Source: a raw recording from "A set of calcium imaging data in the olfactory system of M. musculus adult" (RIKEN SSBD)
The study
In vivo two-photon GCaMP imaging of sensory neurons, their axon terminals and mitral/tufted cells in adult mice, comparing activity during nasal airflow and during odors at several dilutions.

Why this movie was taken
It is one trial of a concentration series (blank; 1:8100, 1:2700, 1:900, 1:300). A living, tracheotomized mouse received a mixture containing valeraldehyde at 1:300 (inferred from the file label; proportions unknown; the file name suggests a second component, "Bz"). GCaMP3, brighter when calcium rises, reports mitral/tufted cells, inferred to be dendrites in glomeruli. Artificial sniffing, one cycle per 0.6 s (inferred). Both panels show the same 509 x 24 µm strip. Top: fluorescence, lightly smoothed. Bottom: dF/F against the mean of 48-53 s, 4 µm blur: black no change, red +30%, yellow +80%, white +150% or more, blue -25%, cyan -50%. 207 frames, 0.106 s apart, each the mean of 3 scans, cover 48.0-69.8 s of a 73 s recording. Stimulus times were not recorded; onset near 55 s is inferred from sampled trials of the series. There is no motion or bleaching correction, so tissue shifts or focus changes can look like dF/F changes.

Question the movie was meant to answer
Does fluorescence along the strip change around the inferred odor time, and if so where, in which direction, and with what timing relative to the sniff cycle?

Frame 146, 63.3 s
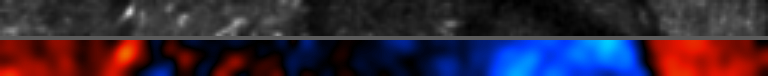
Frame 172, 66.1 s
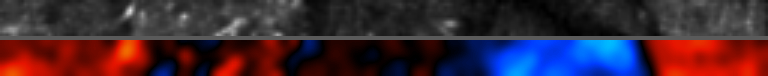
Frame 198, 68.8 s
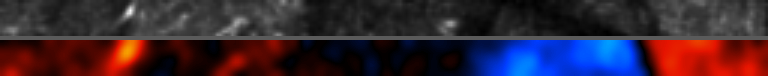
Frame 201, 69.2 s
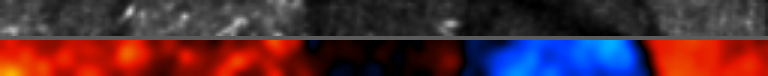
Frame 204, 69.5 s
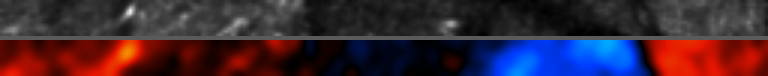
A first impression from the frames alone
A second, lasting rise follows odor offset. After the odor-driven rise decays to about +5% at 62.4 s, this stretch climbs again to +20-30% by 63.3 s and holds about +20-35% until the recording ends. Because it first falls and then rises, slow clearance of odor calcium cannot explain it. It is the opposite of the lasting loss in the adjoining tufts, as it was opposite them in the airflow cycle. Release from inhibition by the tuft glomerulus, a rebound, or a persistent state are candidates (inference).

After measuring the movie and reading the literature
Glomerular output rises again after strong odor
In one patch of a mouse's smell centre, the signal fell when a strong odor ended and then climbed again for several seconds; this happened in the single trials at the two strongest of four doses, and its cause was not tested.

What could not be tested comes first: no valve record, repeat trials, varied odor durations, focus marker or silencing exist here, so cause and mechanism stay open.

What is seen: in 2 of 4 odor trials, the glomerular stretch at the right of the strip falls after odor and then rises again. At 1:300 it drops to +19% of rest at 62.4 s, climbs to about +50% and holds to the file's end at 69.8 s. At 1:900 it drops to +12%, reaches +42% at 65.5 s and fades to about +21%. At 1:2700 there is a raised tail but no dip; at 1:8100 and in the blank, any change is within drift. A dip-and-rise index of 0.293 and 0.239 exceeds all 85 overlapping unstimulated windows (maximum 0.147), and the pattern is confined to this stretch among regions that stay above baseline.

Could processing have made it? Each frame averages three scans, the display is 8-bit and smoothed, and the clip omits the last three seconds. Averaging and smoothing cannot turn a monotonic decay into a second rise; imposed lateral shifts change the mean by under 1%, and the stretch is not clipped. A change of depth is not excluded, and "lasting" means only up to 7 s. The blank is a weak control: it starts brighter, has a different image, responds in its middle stretch and shows a small dip at 62.6 s, within its own drift.

What it means is inferred. Release by the neighboring tuft glomerulus fits poorly: at 1:300 the tufts have no event at 62.4 s, and at 1:900 tufts and stretch recover together (r +0.91). Lingering odor alone fits poorly, because the region that responds fully at 1:8100 is near or below rest by 63-64 s, though adaptation could hide it. A lasting after-response briefly interrupted by suppression is slightly preferred to a separate off response. Against that preference, the rise alone matches the odor pattern only moderately at 1:300 (r 0.56) and poorly at 1:900 (0.21). Reduced sniff locking is not special to the raised state, since 1:2700 shows it at baseline.

The nearest paper opened reports both on and off responses in 28 of 500 glomerular output measurements; off responses and rebound are also printed for juxtaglomerular cells and off responses for mitral cells. What is left is the dip and sustained rise at the two top doses, from single trials in one mouse. A paper on odor afterimages could not be opened, nor the source paper found. I rate it real but modest: a further case of a known kind.

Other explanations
These overlap, so they need not sum to one.

Release from inhibition by the tuft glomerulus (0.1). For: at 1:300, the strongest and longest tuft loss accompanies the largest late rise. Against: 1:300 tufts are dark from about 56.5 s with no event at 62.4 s; at 1:900 both recover together (r +0.91). Silencing was not possible. Release from another odor-driven glomerulus remains open: the bright one half-decays at 61.65-61.76 s.

Residual odor as a contributor (0.2). For: several places stay raised; the tail is largest at the top dose. Against: the bright region, which responds fully even at 1:8100 (about +2.1), is at +0.03 (1:300) and -0.17 (1:900) by 63-64 s; a simple residue gives no dip. Adaptation or the other component keeps it open.

Valve or airflow transient at odor offset (0.1). For: the blank is not inert: its middle stretch rises +0.245 at 55.5-61 s, so the switch or carrier acts. Against: the blank's own offset leaves this stretch within drift.

Focus change (0.07). Against: opposite signs across the strip, steady image pattern in the middle and far left (r 0.94-0.95). For: pattern change in the stretch and bright region at 1:300; no inert marker.

Spontaneous fluctuation (0.04). For: 0.237 swing before odor at 1:300. Against: 2 of 4 trials exceed all 85 null windows at the same time.

Indicator decay alone: excluded, the signal falls then rises. Saturation: none in the stretch. Bleaching: wrong direction.

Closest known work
PMC8474650 (passages opened): nearest. Mouse glomerular bulb output: 28 of 500 measurements had both an on and an off response, 2 of 500 an off response, others off-activity then suppression; such dynamics not seen in the input. Same: on plus off signals in glomerular output. Differs: wide-field, repeated 3-s odor. Left as new: a dip, then a rise held up to 7 s, seen at the two highest of four doses in single trials; the passages read do not describe this.

PMC3578271 (passages opened): juxtaglomerular neurons; 3% off responses, 2% of glomerular regions; off latency follows odor duration; rebound above prestimulus firing in 4 of 7 inhibited neurons. Differs: other cells; rebound followed inhibition, whereas this stretch was excited.

PMC4219419 (passages opened): mitral cells occasionally show off responses; none in almost 1000 external tufted cell-odor pairs.

PMC8059884 (passages opened): glutamate signals on mitral/tufted dendrites may return slowly to baseline after offset; no dip then rise in the passages read.

PMC6397952 (passages opened): mitral/tufted cells selective for concentration decrements, scaled by step size; a per-sniff effect.

PMC5719977 (passages opened): cites Patterson et al. 2013 on an odor afterimage (PMC3761593), close by title but not in the open collection, so not read.

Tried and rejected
Tuft release as driver: tufts and stretch do not move oppositely after offset. Lateral shift: imposed shifts cannot make the rise. Shared strip-wide drift: post-odor correlations of other regions with the stretch change sign between trials. Raised state as a loss of sniff locking: dropped (2700). Fraction of rising pixels: dropped as evidence, since the blank gives 93%. Dip as coinciding with a sniff reset: in the blank the stretch keeps its phase across 62.4 s (180 and 177 degrees) although the bright region moves from 301 to 319 and back to 299; inconclusive.

Blank as control: brighter stretch at rest (0.286 against about 0.13), different image (r 0.62-0.74 with odor trials) and a response of its own in the middle stretch, so it may be at another depth or state. Trial order is unknown. One search was refused.

